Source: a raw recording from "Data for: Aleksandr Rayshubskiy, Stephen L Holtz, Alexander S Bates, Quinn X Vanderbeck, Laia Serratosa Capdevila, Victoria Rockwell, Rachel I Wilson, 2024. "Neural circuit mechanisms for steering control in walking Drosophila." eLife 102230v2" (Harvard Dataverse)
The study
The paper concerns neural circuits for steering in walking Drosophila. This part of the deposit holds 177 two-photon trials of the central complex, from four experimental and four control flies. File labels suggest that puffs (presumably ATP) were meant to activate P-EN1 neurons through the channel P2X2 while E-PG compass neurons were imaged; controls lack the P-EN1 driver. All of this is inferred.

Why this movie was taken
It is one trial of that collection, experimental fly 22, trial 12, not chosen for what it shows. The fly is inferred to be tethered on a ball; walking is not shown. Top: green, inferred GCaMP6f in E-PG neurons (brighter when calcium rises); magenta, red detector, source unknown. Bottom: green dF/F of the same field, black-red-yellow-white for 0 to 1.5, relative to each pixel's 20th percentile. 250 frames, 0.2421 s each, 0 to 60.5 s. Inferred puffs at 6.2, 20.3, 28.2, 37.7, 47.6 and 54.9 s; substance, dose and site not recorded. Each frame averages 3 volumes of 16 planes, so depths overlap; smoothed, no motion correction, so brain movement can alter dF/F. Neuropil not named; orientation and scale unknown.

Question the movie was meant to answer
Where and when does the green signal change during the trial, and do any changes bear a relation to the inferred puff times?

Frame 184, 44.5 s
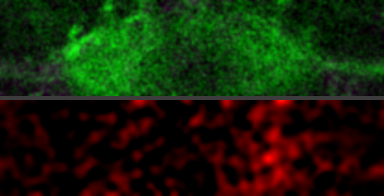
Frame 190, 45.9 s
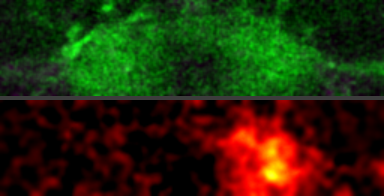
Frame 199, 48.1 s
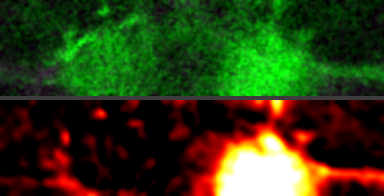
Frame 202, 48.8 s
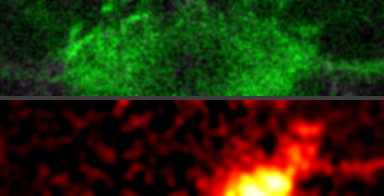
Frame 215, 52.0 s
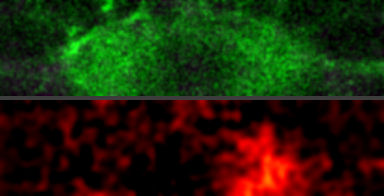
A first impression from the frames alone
The puff response is far larger and wider when a bump already sits beside the driven sector. Seen: at 48.1 to 48.4 s saturated dF/F fills much of the flank and raw GCaMP is the brightest of the trial, whereas the other five responses are compact patches at the field edge. Only before the fifth puff was a strong bump already next to the driven sector. Inference: recurrent E-PG and P-EN excitation may add supralinearly to input near the bump, while inhibition limits input far from it, so gain would depend on bump position. Alternatives are a spontaneous surge (the rise begins by 47.4 s), a larger dose, growth of the response over repeated puffs, or a movement bout, since the brain shifts at 48.1 s.

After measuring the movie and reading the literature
Biggest puff response is mostly earlier activity added
In this one recording the brightest and widest response to a puff came when the puff landed on compass activity that was already surging; with that activity taken out, the puff added about as much as the next puff, so this movie gives no positive evidence that a nearby bump amplifies the drive.

First, the limit: only 1 of 6 puffs in this movie met a bump beside the driven sector, so whether bump position sets gain cannot be decided here. What can be decided is whether the fifth response needs such gain. It does not.

Compass neurons carry a bump of activity, and a puff on P-EN1 dendrites makes it jump to a fixed place. The first reader rightly saw that the fifth response was the brightest and widest, and that only then was a bump close by.

Seen. Two events overlap. The bump in the middle of the right flank surged from 0.52 to 0.92 to 1.49 dF/F in frames 195 to 197, one wholly and one mostly before the puff, then gained only 0.04. One similar surge, to 1.20, came near 43 s without a puff. The puff patch then appeared at its usual place and latency. It added 1.87, against 1.89 for puff 6, whose bump was far away; the series was 0.89, 1.25, 1.70, 1.41, 1.87, 1.89. A sum of the 43 s surge, the standing bump and an evoked template explains about 90% of the variance, with an evoked part 1.01 times puff 6; the method recovers injected gains.

Against this reading. The evoked part is 1.21 times puffs 3-4 and 1.45 times puffs 1-4. The patch integral is slightly above puff 6 (1.51 against 1.35), and mid-flank and whole-flank increments exceed the trend when the baseline includes the start of the surge. Residuals are positive at the peak and negative later. A modest gain of order 20% could hide here, as could surge decay.

Other movies. In 3 of 3 other puffed experimental movies increment did not follow bump distance (rho -0.09, -0.10, 0.40), but only 2 of 15 puffs had a bump within about 75 degrees. Growth with puff order does not recur in every fly (0.54, 0.00, 1.00). One control movie has no consistent evoked patch.

Processing. Averaging 16 planes and 3 volumes overlays neighbouring depths and 0.24 s of time, so two distinct events can look like one wide response; this plausibly helped. The driven sector is cut off by the field edge, so true width is unknown. The display clips, but raw pixels hardly saturate. Lateral movement is excluded as main cause; axial movement is untested.

Untested: what caused the surge (a turn is possible; PMC5440168 reports amplitude varying with angular velocity) and why responses grew. The nearest paper opened is the source, PMC12279373. Nothing new remains beyond one chance overlap.

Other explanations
1. Supralinear gain near the bump. For: largest peak, 1 of 1 near-bump puff in this movie; evoked part 1.21 times puffs 3-4. Against: 1.01 times puff 6, which had a far bump; no distance relation in 3 of 3 other flies, weak test. About 8%.
2. Growth over successive puffs, or changing dose. For: increments rise 0.89 to 1.89, rho 0.94, though puff 4 is below puff 3. Against as a general rule: rho 0.54, 0.00, 1.00 in the other three flies, n=4-6. It can account for the size of puff 5's increment but not for the pre-puff surge; part of the best explanation. Dose is not recorded.
3. Movement or focus shift as main cause. For: 3-3.5 px shift at frame 199. Against: brightening comes first, lasts into well-aligned frames 200-201, survives registration. Axial movement is untested. Under 5%.
4. Turning or walking bout causing the surge. For: shifts of about 1-1.5 px in frames 193-195; bump amplitude varies with angular velocity in PMC5440168. Untestable without walking. Compatible with the best explanation.
5. Puff logged late, so the surge is evoked. Against: patch step at frame 198 has the usual latency; the early surge is centred higher in the flank; 1 similar surge occurred without a puff. About 5%.

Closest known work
PMC12279373 (opened, passages): nearest; same preparation, puff-evoked bump jump to a fixed place, analysed as position. It does not, in the passages read, analyse evoked size against prior bump position. PMC5440168 (opened, passages): bump amplitudes, but not half-widths, vary with angular velocity; could explain a surge near a turn, with no puff on a bump. PMC5306390 and PMC5529380 (search results only, not opened): ring-attractor models. Green et al. 2019, cited as origin of the method, was not found in my searches. Nothing is left as new: what remains is one chance overlap of two known kinds of event; the gain question is untested.

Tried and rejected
Registration by left half or whole field: conclusion unchanged. Baselines of 3 pre-puff frames, last pre-puff frame, puff frame: puff 5 patch increment 1.87, 1.78, 1.70 against puff 6 1.89, 1.88, 1.83. First additive template without a surge term under-predicted the first three frames (0.497/0.350, 0.548/0.356, 0.582/0.463) and over-predicted later ones; replaced by the fit with a surge term, whose surge scale and timing were free. Its injection control shares the fitted surge shape, so it tests recovery of gain, not whether the surge shape is right. Distance correlations -0.20, -0.09, -0.10, 0.40: underpowered. The control's distance correlation (0.82, p=0.02) and negative relation to prior level (-0.89, p=0.01) come from a noise-chosen ROI and were set aside. fly17's 17.1 s puff (71 deg, largest of its trial) would favour the rival, but is a double pulse with an ill-defined bump (PVA 0.26); fly23's 16.4 s puff (64 deg) gave 1.02 among 0.85-1.34. Red over the flank changed only 1-2 grey levels.

